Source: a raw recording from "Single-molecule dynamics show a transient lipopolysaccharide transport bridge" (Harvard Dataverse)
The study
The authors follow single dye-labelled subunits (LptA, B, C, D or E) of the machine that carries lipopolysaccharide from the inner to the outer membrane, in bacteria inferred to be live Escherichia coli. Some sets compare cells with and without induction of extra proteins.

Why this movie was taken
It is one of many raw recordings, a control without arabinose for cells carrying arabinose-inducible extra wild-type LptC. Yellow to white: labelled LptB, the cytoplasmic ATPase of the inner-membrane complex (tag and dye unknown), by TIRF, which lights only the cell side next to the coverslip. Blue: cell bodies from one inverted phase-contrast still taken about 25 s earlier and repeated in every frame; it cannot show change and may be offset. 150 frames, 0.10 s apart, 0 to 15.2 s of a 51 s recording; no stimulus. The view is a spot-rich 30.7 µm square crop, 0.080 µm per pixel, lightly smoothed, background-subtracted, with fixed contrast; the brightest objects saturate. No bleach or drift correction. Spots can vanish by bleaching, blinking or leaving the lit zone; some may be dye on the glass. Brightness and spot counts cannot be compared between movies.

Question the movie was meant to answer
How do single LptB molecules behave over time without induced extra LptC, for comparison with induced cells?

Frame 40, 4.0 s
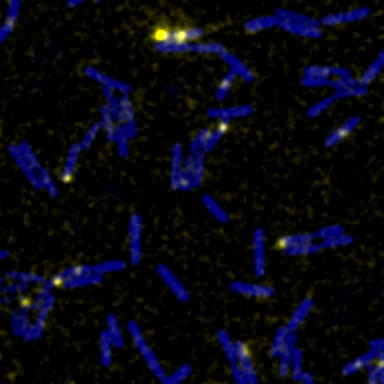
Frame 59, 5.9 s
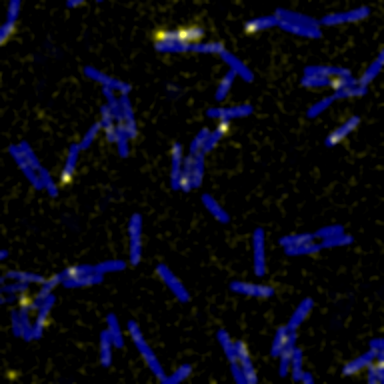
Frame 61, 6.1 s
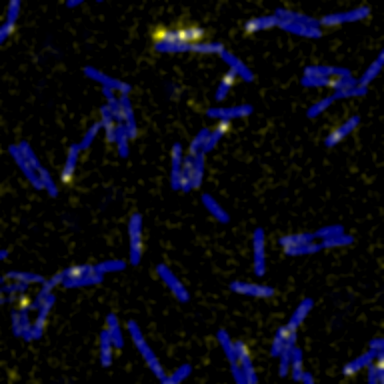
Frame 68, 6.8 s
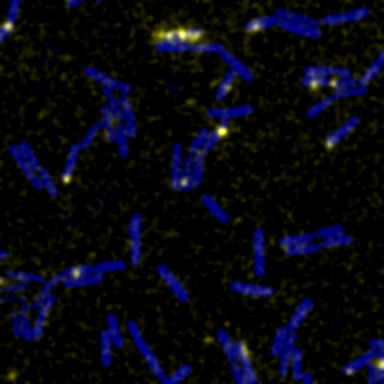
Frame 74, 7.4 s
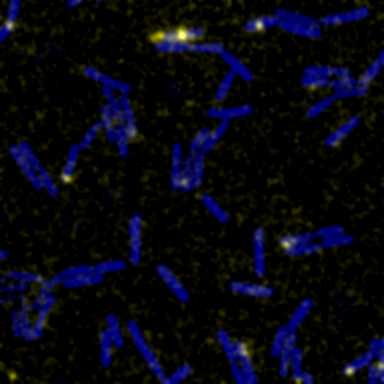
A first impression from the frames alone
LptB seems to return to the place it held earlier after about seven seconds of wandering and dark gaps. Frames: LptB holds one place from about 2.8 to 6.6 s, drifts away along the cell, and is seen with gaps at several places up to about 0.8 µm off. By 13.9 s a compact spot lies within roughly 0.15 µm of the original hold, then is lost by 14.3 s. Intermediate positions near those of 1.0-1.4 s are also revisited at about 7 s and 13 s. Knowledge: outer-membrane proteins such as LptD move very little, so an outer-membrane partner could act as a fixed docking site. Inference: the machine may come apart and re-form at the same LptDE, a kind of site memory. The accessible strip of cell is short, so chance return is quite possible, and it may be a second molecule.

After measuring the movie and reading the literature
LptB spot passes its old site without re-docking
A fluorescent LptB spot sat still on a bacterium for almost four seconds and let go, and a spot later came near that place in just one frame while still moving, so this movie gives no sign that it docked there again.

LptB is the cytoplasmic motor of the inner-membrane half of the LPS machine. If that half docks on an almost immobile LptDE in the outer membrane, LptB should switch between drifting and standing still. The first reader proposed that one spot let go and later returned to the same dock. Three tests of that idea cannot be run here: whether it is one molecule, whether LptD marks the place, and the last 36 s.

The first half is right, for this one event. The spot stands still for 38 of 38 frames (2.8-6.6 s) with a scatter of 22-26 nm per axis, as still as fixed spots in the field. It then moves off at about 0.18 µm per frame, reaches 1.1 µm, fades abruptly and is not convincingly seen for about 1.7 s. A transient bridge could look like this, but the movie does not show that the hold is a bridge.

The return fails. Of 25 late localisations, one is within 0.15 µm of the old site (frame 137, 0.146 µm) and none within 0.10 µm. Around it the spot is still wandering: frames 129-138 are centred 0.25 µm away with an rms radius of 109 nm, against 24-37 nm in the hold, and fixed spots shift by about 30 nm at most. A true return would have been seen: the pasted hold gave 38 of 38 detections within 0.10 µm, the real frames 0 of 24.

Chance is enough. Confined diffusion gives such a near pass in 25-31% of runs over frames 129-138 and 41-49% over 114-139. The 'revisited' intermediate places do lie 0.155-0.198 µm apart, but they are loose slow stretches of a kind that diffusion produces in most runs; a ten-frame stretch as tight as the hold almost never arises that way.

Some measurements lean the other way. Four late frames fall within 0.2 µm, and the spot was near this place before the hold too. Late brightness resembles the hold, so it may be the same molecule. Across six movies a strict search found 0 re-holds in 15 departures, but only 3 are clean by eye, so this says little about LptB in general. A looser search gave 3 of 53 at two places, neither clean by eye.

The source paper could not be opened; only its title was available. The nearest paper opened, PMC11912417, already shows immobile outer-membrane proteins and scattered LptD islands. A fixed dock is therefore plausible, but this spot gives no evidence of site memory.

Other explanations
1. A second labelled molecule appeared after the dark gap (a variant compatible with the best explanation; about 50%). For: nothing convincing in frames 97-113 and a one-frame fall at 73-74. Against: late amplitude (about 200-220) resembles the hold (223), so blinking or leaving the lit zone also fits. Cannot be decided.
2. Re-docking at the same LptDE, under 3% for this event. For: one frame at 0.146 µm. Against: scatter of a held spot is about 25 nm per axis; no frame is within 0.10 µm.
3. A touch shorter than one 0.1 s exposure: not excluded, and nothing supports it.
4. Drift: excluded as the cause of the 0.25 µm offset (fixed spots shift about 30 nm at most).
5. Hold from a snag on the glass: unlikely, since the spot moves off along the cell, but not ruled out.
6. A preferred or slow region of the cell end, from geometry or brightness at the pole: possible; loose slow stretches lie 0.155-0.198 µm apart, but diffusion alone produces such stretches.

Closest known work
Nearest opened: PMC11912417 (passages read): LPS and outer-membrane proteins are immobile, LptD forms scattered islands. Same: supports a fixed outer partner. Differs: does not follow LptB or test returns.
PMC5147803 (passages read): single TonB and FepA in live E. coli, confined to 0.27 and 0.18 µm radius, with simulated confinement. Differs: other proteins, no re-docking test in the passages read.
PMC12498426 (passages read): in vitro NMR; cites the source for LPS extending bridge lifetime; no tracking.
PMC10842706 (source; could not be opened): same data; the title states a transient bridge.
PMC5691105 (search abstract only): intermittent transient immobilisation of GPI-anchored proteins in animal cells; not bacterial.
PMC9972910 (word search, no match): Lpt genetics.
Left as new: nothing, since the return is not shown.

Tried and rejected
Drift: rejected with three fixed spots. My first tracker lost the hold in some frames because its window edge lay too close; replaced by Gaussian fits with saturated pixels censored. Looser pairing of dwells gave many apparent re-holds, mostly flickering spots that stayed put, so visible departure was required. That search finds pasted returns of 8 frames or more, and of 5 frames with the looser limit. My earlier upper limit of 18% from 0 of 15 is withdrawn, because only 3 of 15 departures are clean by eye. Brightness as identity test: rejected, since depth in the TIRF field changes it and frames 67-73 saturate.
Processing: cropping, smoothing, 2x enlargement (native pixel 0.16 µm) and 100 ms averaging blur mobile spots and could hide shorter touches, and 2D projection shortens paths round the cell end and makes near passes more likely; none could turn a still spot into the late 109 nm scatter while fixed spots stay still. The 15.2 s excerpt could miss a later return.

